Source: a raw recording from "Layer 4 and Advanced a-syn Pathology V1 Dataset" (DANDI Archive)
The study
Alpha-synuclein preformed fibrils, which seed Lewy-like aggregates, were injected into mouse primary visual cortex (V1), and neuronal calcium was imaged in vivo: layer 4 at 3-6 months, and Thy1-jRGECO1a mice at an advanced stage, 11-13 months. The files do not say whether this mouse received fibrils or was a control.

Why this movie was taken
It is one of many runs collected to follow V1 activity, here 13 months after injection in a live mouse. The run is labelled DG, read as drifting gratings; stimulus times are not stored. jRGECO1a, a red calcium indicator in excitatory neurons, brightens when they fire; it does not label aggregates. Left: fluorescence. Right: the same field as dF/F against each pixel's 30th percentile in the clip, 0% (black) to +22% (white); fine speckle is noise and embossed edges are tissue motion. The clip covers 0-59.6 s in 150 frames, about 0.4 s apart, each averaging 4 raw frames (10 Hz; raw frames 142-741 of 1500). Frames were rigidly aligned (largest shift 2 px) and smoothed in time and space, so brief or faint events may be blurred; bleaching was not corrected. Spatial scale is not recorded; orientation may be rotated or mirrored. The clip was not chosen for its content and may be uneventful.

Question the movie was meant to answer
Does fluorescence in this V1 field change during a visual stimulation run, and if so where, when and for how long?

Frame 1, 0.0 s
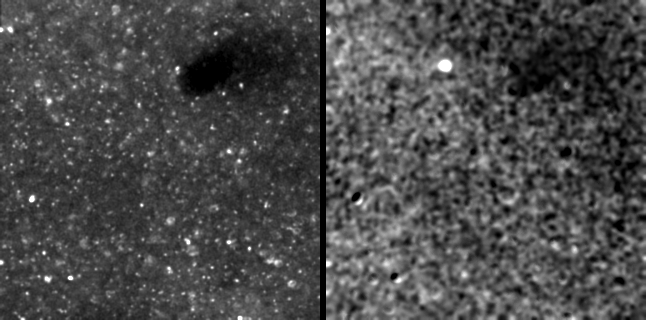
This is a plane of living visual cortex in which excitatory neurons carry jRGECO1a, set in a dense felt of their dendrites and axons. Spikes open voltage-gated calcium channels, calcium binds the sensor, and a soma brightens quickly, then fades over roughly a second as pumps clear the ion. In healthy V1, drifting gratings drive sparse subsets of neurons tuned to orientation and direction; the run asks whether such responses appear here, 13 months after injection, in a mouse whose treatment is unknown.

The resting tissue shows diffuse neuropil, a few faint rounded or ring-like profiles that are probably somata with dim nuclei, and many steady bright puncta. The puncta could be neurites in cross-section, sensor stored in lysosomes (known for jRGECO1a) or lipofuscin in an old brain; they cannot be read as synuclein aggregates. The dark elongated gap is probably a blood vessel, or the shadow of one above.

Most of the population is near baseline, but one compact, soma-sized site to the side of the vessel is already at the top of the dF/F scale, consistent with a neuron caught mid-burst. A thin bent streak elsewhere may be an active neurite. Paired dark and bright edges on puncta are tissue motion, not calcium.

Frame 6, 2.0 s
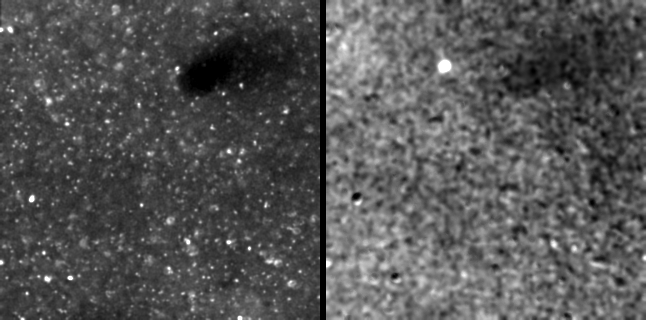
The compact site beside the vessel holds its calcium signal almost unchanged for 2 s. In raw fluorescence it is a rounded spot about twice as bright as the neuropil beside it, and by 2.0 s it has lost no more than about 5% of that excess. In other Thy1-jRGECO1a mice the signal halves within about 0.2 s once V1 cells stop responding (PMC6181368), so one brief burst does not suffice. If the site is a neuron, it is probably firing repeatedly, with each calcium influx arriving before pumps have cleared the last. A bright structure that is not reporting calcium cannot be excluded from so short a stretch.

The bent streak behaves differently: it dims by 0.4 s and is lost in the speckle by 0.8 s. That would suit calcium being cleared from a thin neurite, but the streak is too faint to exclude motion or noise.

The neuropil brightens diffusely by only about 2%, and no clear group of somata switches on. A weak shared input is possible, as is a small focus shift, so no grating response can be claimed yet.

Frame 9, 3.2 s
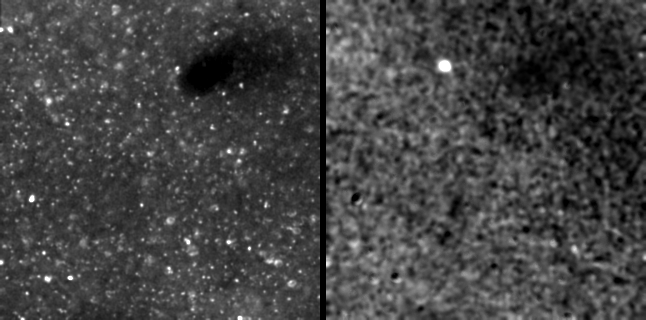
The neuropil's diffuse signal, highest at about 2.0-2.4 s, falls by about 3% across the whole field by 3.2 s, in similar proportion beside the vessel and far from it. A rise and fall over a few seconds suits many dendrites and axons sharing a weak input, then clearing calcium as it wanes. No group of somata brightens or dims with it, so this is not a tuned-cell response. A small axial movement or a change in light absorption by blood could produce the same broad dimming, although the even spread gives no reason to single out this vessel. The edge pairs on the bright puncta barely change, so sideways motion is an unlikely cause.

The compact site beside the vessel keeps nearly all of its excess fluorescence while its surroundings dim, so its signal is local rather than part of the shared fluctuation. At more than 3 s, it needs sustained firing, unusually slow calcium clearance, or a structure that is simply brighter now than later. Without stimulus times, neither signal can be tied to a grating.

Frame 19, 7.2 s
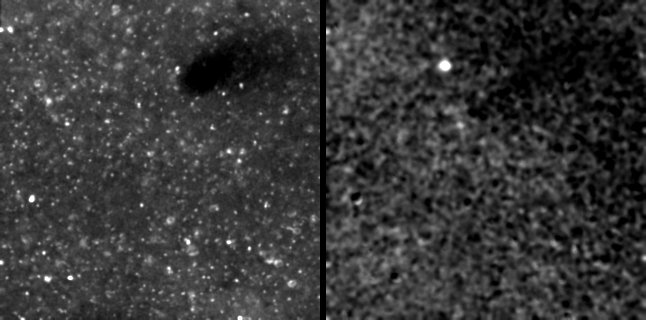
The neuron-like site beside the vessel begins to lose calcium signal. Its excess over nearby neuropil is about 0.87 of the starting value at 4.8 s and about 0.7 at 6.4-7.2 s, although its centre still tops the dF/F scale. It fades in place and without changing width, as falling calcium would allow. This is a slow decline, so a single ordinary burst cannot explain it; gradually weakening firing, slow clearance or a structure leaving the plane could.

A second, smaller focus below it switches on between 5.2 and 5.6 s, reaches about 13% dF/F by 6.0 s and is still that bright at 7.2 s. It stands clear of the noise and the tissue is not sliding sideways, so a neurite or a small part of a soma taking up calcium is plausible. Its onset coincides with the first site's fall, so a slight depth change cannot be excluded.

The neuropil dims by a further 2% or so, in nearly equal proportion around the vessel and far from it, and vessel size does not change. That gives no support to local dilation; waning shared input, a focus shift or bleaching remain open. No group of somata responds together.

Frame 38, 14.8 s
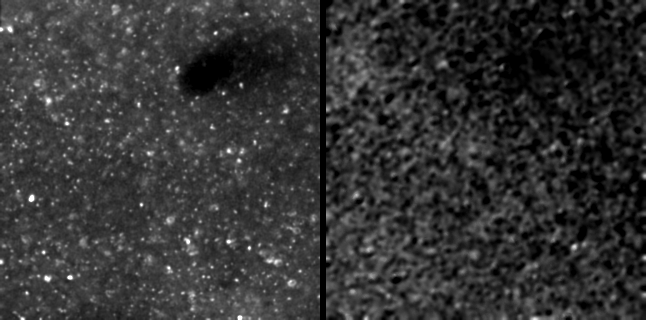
The neuron-like site beside the vessel loses most of its calcium signal, in steps rather than by one abrupt stop. Its excess over nearby neuropil is about 0.6 of the starting value from 9 to 11.2 s, drops to under 0.4 by 12.0 s and to about 0.2 by 13.6-14.8 s. Such a staircase suits repeated firing that weakens in stages, because the sensor itself would lose calcium in well under a second. The site fades in place and at constant width while neighbouring puncta persist, which makes a whole-plane focus shift an unlikely cause, but a local structure leaving the plane remains possible.

The second focus, below it, stays near 12% dF/F until 8.4 s, has about halved by 9.2-10.4 s and is gone by about 11.2 s. An episode of roughly four seconds is also longer than a single brief burst should produce.

The neuropil brightens by about 1.5% at 8.4-8.8 s and again at 10.0-10.8 s, then dims. The tissue is displaced slightly at both times, so movement is a strong alternative to shared input. No group of somata switches on, and neither local signal can be tied to a grating.

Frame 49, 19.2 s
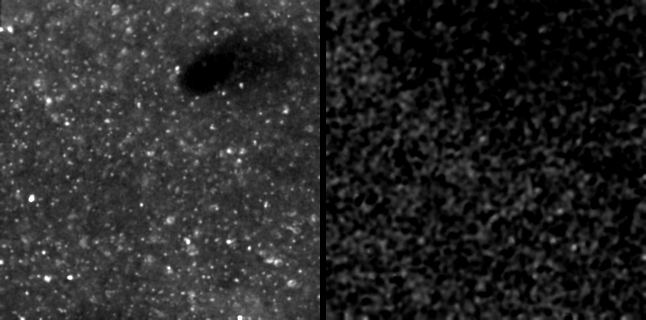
The neuropil loses more signal, but in steps. It dims by 15.6 s, stays low with small fluctuations to 18.4 s, then drops about 2% across the whole field by 19.2 s, leaving most tissue around and beyond the vessel at or below its dF/F baseline. Bleaching alone should not fall this unevenly. The drop is similar near and far from the vessel, vessel size is steady, and the shadow darkens proportionally less than the tissue, so nothing points to that vessel in particular. A field-wide change in light absorption, a slight axial movement or less shared synaptic input could each contribute.

The neuron-like site's faint remnant weakens further by about 17.6 s and does not re-ignite, so any firing behind it has not visibly resumed. The small focus far from the vessel at 16.4-17.6 s lies on a steady bright punctum and varies by only a few percent, so it gives no evidence of calcium entering a neurite. No group of somata switches on, so the interval gives no evidence of a grating response.

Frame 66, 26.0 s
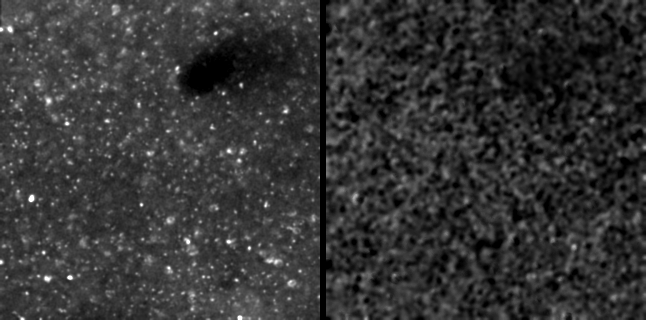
The neuropil recovers its signal in two unequal steps. It regains about 1% by 21.6 s, near and far from the vessel alike, and falls back by 24.8 s. By 26.0 s it brightens by about 3% across nearly the whole field. This reversal shows that the earlier loss was not simply bleaching, and a rise within about 1.2 s is fast for blood volume alone. The tissue does not move measurably sideways, and the bright puncta gain proportionally less (about 1.8%) than the diffuse neuropil (about 2.6%), whereas a simple change in light transmission should scale both alike. Shared calcium influx into many neurites is therefore a reasonable candidate, though a depth change remains possible. Running increases visually driven calcium signals in V1 excitatory neurons (PMC5030095), but V1 neurons carrying calcium-insensitive GFP also brighten by about 1% at running onset (PMC12119086), and behaviour is not shown here.

The neuron-like site beside the vessel stays quiet, and no group of somata switches on. A small focus on a bright punctum persists far from the vessel, without the rise and decay expected of a brief calcium transient. This is still not a grating response.

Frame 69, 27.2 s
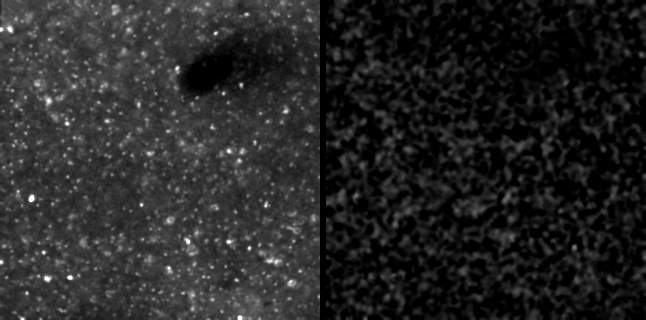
The neuropil loses its brief field-wide brightening within about a second: it is still high at 26.4 s, clearly lower at 26.8 s, and by 27.2 s has lost 2-3%, in similar proportion near the vessel and far from it. That pace suits calcium being pumped out of many neurites after a short shared input, and it is fast for blood volume. The sensor itself decays faster than this, so the input would have waned over several hundred milliseconds, although the averaging of frames also stretches the fall. The tissue stays within a small fraction of its resting position sideways, and all sides of the large punctum dim together, so lateral movement is an unlikely cause; a brief change in depth cannot be excluded.

The neuron-like site beside the vessel stays silent, and no group of somata rises or falls with the neuropil. The small focus on a distant bright punctum persists while its surroundings dim, again unlike a brief transient. Nothing here resembles a tuned grating response.

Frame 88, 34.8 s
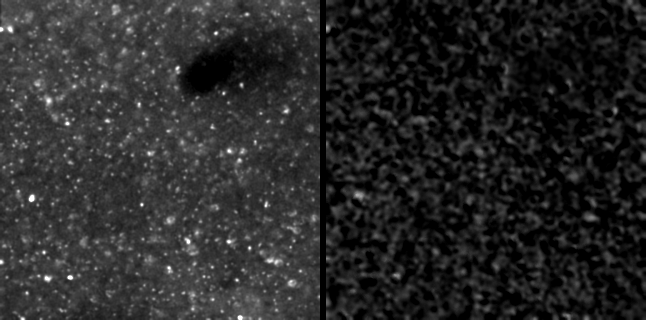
The neuropil goes through another shared fall and recovery, with no clear sign of neurons firing as a group. After a slight rebound at 28.8 s, its signal sinks to its lowest of this interval at 31.6 s. It then climbs by about 3% to a peak at 34.4 s and is already falling by 34.8 s. Repeated reversal argues further against bleaching as the main cause. The tissue begins to slide at about 32.8 s and is displaced most at 33.6 s, giving the embossed edges on the puncta. The neuropil peaks 0.8 s later, when the tissue has partly slid back, so sideways displacement alone does not set its brightness. A depth change, or arousal that drives movement and input together, could link the two.

The neuron-like site beside the vessel remains silent. Two small foci away from the vessel brighten by about 10% for one to two seconds at 32.4-33.6 s, and another faint spot appears at 34.4-34.8 s. They could be neurites, but they are no larger than the strongest noise and accompany the movement. The small focus on a distant punctum, still visible at 29.6 s, is lost by 34.8 s. No grating response is evident.

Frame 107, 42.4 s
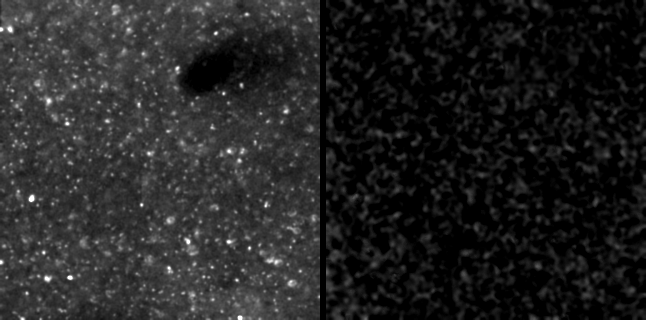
The neuropil again loses and regains signal together, still with no group of somata switching on. It falls sharply by 35.6-36.0 s, recovers by 38.4 s, then sinks to its lowest level at 41.2-41.6 s, with only a slight return at 42.4 s. At 36.0-37.2 s many puncta brighten along the same side, so the tissue has moved, and an accompanying change in depth could explain that first dip without any change in firing.

The second fall is different: the edge signals weaken as the neuropil dims and are almost gone by 42.4 s, so sideways displacement alone does not explain it. Weaker shared input, more blood absorbing light or a small depth change remain possible. The loss, about 2-3%, is nearly equal beside the vessel and far from it, which makes a purely local vascular cause less likely; bleaching could add to it.

The neuron-like site shows no renewed rise. The faint spot seen at 34.8 s is gone by 36.0 s, so it was probably noise or motion. No grating response is evident.

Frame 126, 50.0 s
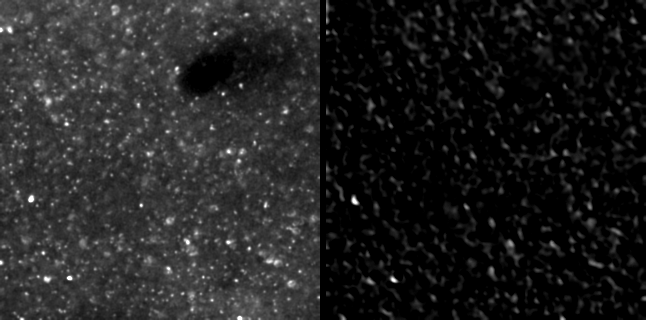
The cortex is mainly being moved here rather than showing a clear change in firing. At 43.6-44.8 s the large punctum brightens on one flank, and a narrow strip appears along the vessel's near border. Tissue sliding toward the vessel's far end would produce both. A brief narrowing of the vessel could also light that border, but would not explain the puncta. The strip is gone by 46.4 s, and from about 48 s the large punctum is bright on its opposite flank, with similar edges spreading across the field by 50.0 s. The displacement has therefore reversed, by about 0.25% of the field's width in all, probably through posture or slow brain drift.

The neuropil stays low, with a partial return at 44.8-46.4 s and its deepest dip at 47.6-48.0 s. It then regains nearly 2% by 50.0 s, but that diffuse return develops while the tissue is displaced, and most tissue between the edges remains at or below its dF/F baseline. It is therefore not good evidence of shared calcium influx.

The neuron-like site shows no renewed rise, and no group of somata switches on, so there is still no identifiable grating response.

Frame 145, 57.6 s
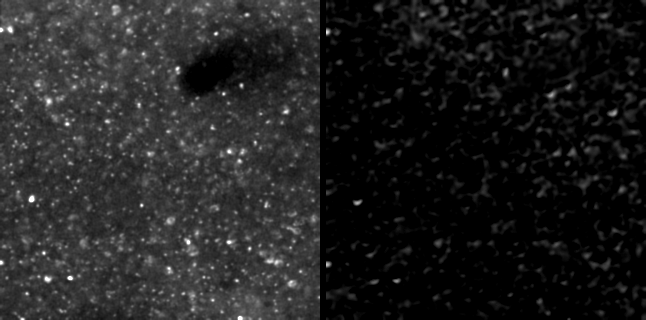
The cortex keeps shifting, and its neurons give no clear sign of firing together. The tissue appears to swing from side to side about every two seconds, toward one side at 50.4 s, the other at 52.0 s, back at 54.0 s and across again by 56.4 s. Each swing is about 0.25% of the field's width, part of which may be left by the alignment. The bright flanks of the puncta follow it, as displacement should produce, whereas calcium entering unrelated neurites need not. Meanwhile the neuropil regains a little diffuse signal, peaking at 52.8 s, then loses 2-3% by 56.4 s, near the vessel and far from it.

At 57.6 s the faint remaining signal lies mainly around and beyond the vessel. That tissue has lost the least over the clip: about 6-7% since 2.0 s, against 11-12% in the tissue farthest from the vessel. It therefore sat closest to its own baseline early and sits above it now, and no local reversal is needed. A slow tilt or depth drift, or uneven bleaching, could cause the gradient. Regional differences in synaptic input cannot be excluded.

The neuron-like site shows no renewed rise, and no somata switch on as a group, so no grating response is identifiable.

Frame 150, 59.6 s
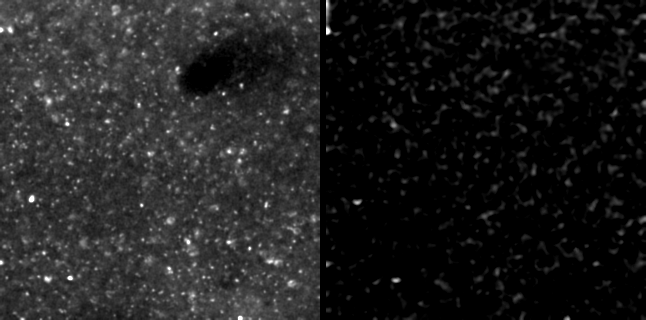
The neuropil gives one last shared flicker: it brightens from 58.0 s, peaks at 58.4 s and is nearly back to its low level by 59.2 s. Rising and falling within about a second would suit a short burst of input to many neurites, cleared as pumps remove calcium. However, the flanks of the two brightest puncta away from the vessel swell at the same peak, the tissue takes on a slanted, embossed texture, and a lit strip appears at the field border from 58.0 s. A small jolt to the brain is therefore the likelier cause, although arousal could produce movement and input together.

The neuron-like site stays quiet and no somata switch on. Over the whole minute, the best candidate for neuronal activity remains that site, bright from the start and fading in steps between about 4 and 18 s. A weaker second candidate is the small focus below it, active from about 5.6 to 10.4 s. Without stimulus times neither can be tied to a grating, and with treatment unknown, the sparse activity cannot be attributed to synuclein pathology.

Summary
In this V1 tissue, jRGECO1a reports calcium entering excitatory neurons as they fire, and pumps normally clear it within a second or two. One compact, soma-sized site beside the vessel is the best candidate active neuron. It starts about twice as bright as nearby neuropil, holds for roughly 4 s, then fades in steps: about 0.7 of its starting excess at 7.2 s, 0.6 at 9-11 s, 0.2 at 14 s and near 0.1 by 18 s. It does not visibly re-ignite. That suits repeated firing that weakened, although its onset was missed and a structure leaving the plane could look similar. A smaller focus below it rises at 5.2-5.6 s, holds about 13% dF/F to 8.4 s and is gone by about 11.2 s.

The neuropil lost about 10% overall but reversed repeatedly, with rises of about 1.5-3.5% near 8.4-10.4, 26.0, 34.4 and 58.4 s and troughs near 31.6, 41.2 and 47.6 s. Tissue movement accompanied all of these rises except the one at 26.0 s. Bleaching may underlie the net loss but not the reversals; shared input, blood absorption and depth changes remain possible. No group of somata switched on together.

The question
The movie answers this partly. Fluorescence does change. The clearest local change is at the site beside the vessel: it is brightest at 0-4 s, clearly weaker by 7.2 s, faint at 13.6-14.8 s and absent at 26.0 s; its steady look on the dF/F scale until about 11.6 s is clipping. The small focus below it is active for about five seconds. The neuropil also changes across the field, over about one to several seconds, on top of a net decline seen by comparing 0.0, 42.4 and 59.6 s. Movement, focus, blood and bleaching could account for much of this; V1 neurons carrying calcium-insensitive GFP also change brightness, rising about 1% at running onset and falling with gratings (PMC12119086). Whether gratings drove any of it is not answered: stimulus times are missing, no repeated somatic response appears, and smoothing may hide weak or brief ones. Treatment is unknown, so pathology cannot be inferred.

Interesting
1. The site beside the vessel took about 14 s to fade, whereas V1 cells in other Thy1-jRGECO1a mice halve their signal within about 0.2 s (PMC6181368), and the largest somatic transients in this mouse at 11 months last about 2-3 s. It could mean persistent firing or impaired calcium clearance, although transient decay was unchanged in another fibril-seeded mouse (PMC8643497). I am confident that the signal is local, but less so that it is neuronal. The full run, z-stacks and targeted electrical recording would test this.

2. The brief neuropil rise at 26.0 s, about 3% up and down within roughly 2.5 s, came without measurable sideways movement, and bright puncta gained proportionally less than diffuse neuropil. That favours shared input to neurites over a simple change in light transmission, with moderate to low confidence because depth was not tracked. A calcium-insensitive second fluorophore, axial tracking and pupil or running records would separate them.

3. Many bright puncta persist throughout with little independent change beyond motion edges. They may be lysosomal sensor, lipofuscin or neurites. I am fairly sure they are steady, but unsure of their identity. Spectral imaging, sensor-negative littermates, and LAMP1 and phospho-synuclein staining of the same field would help.

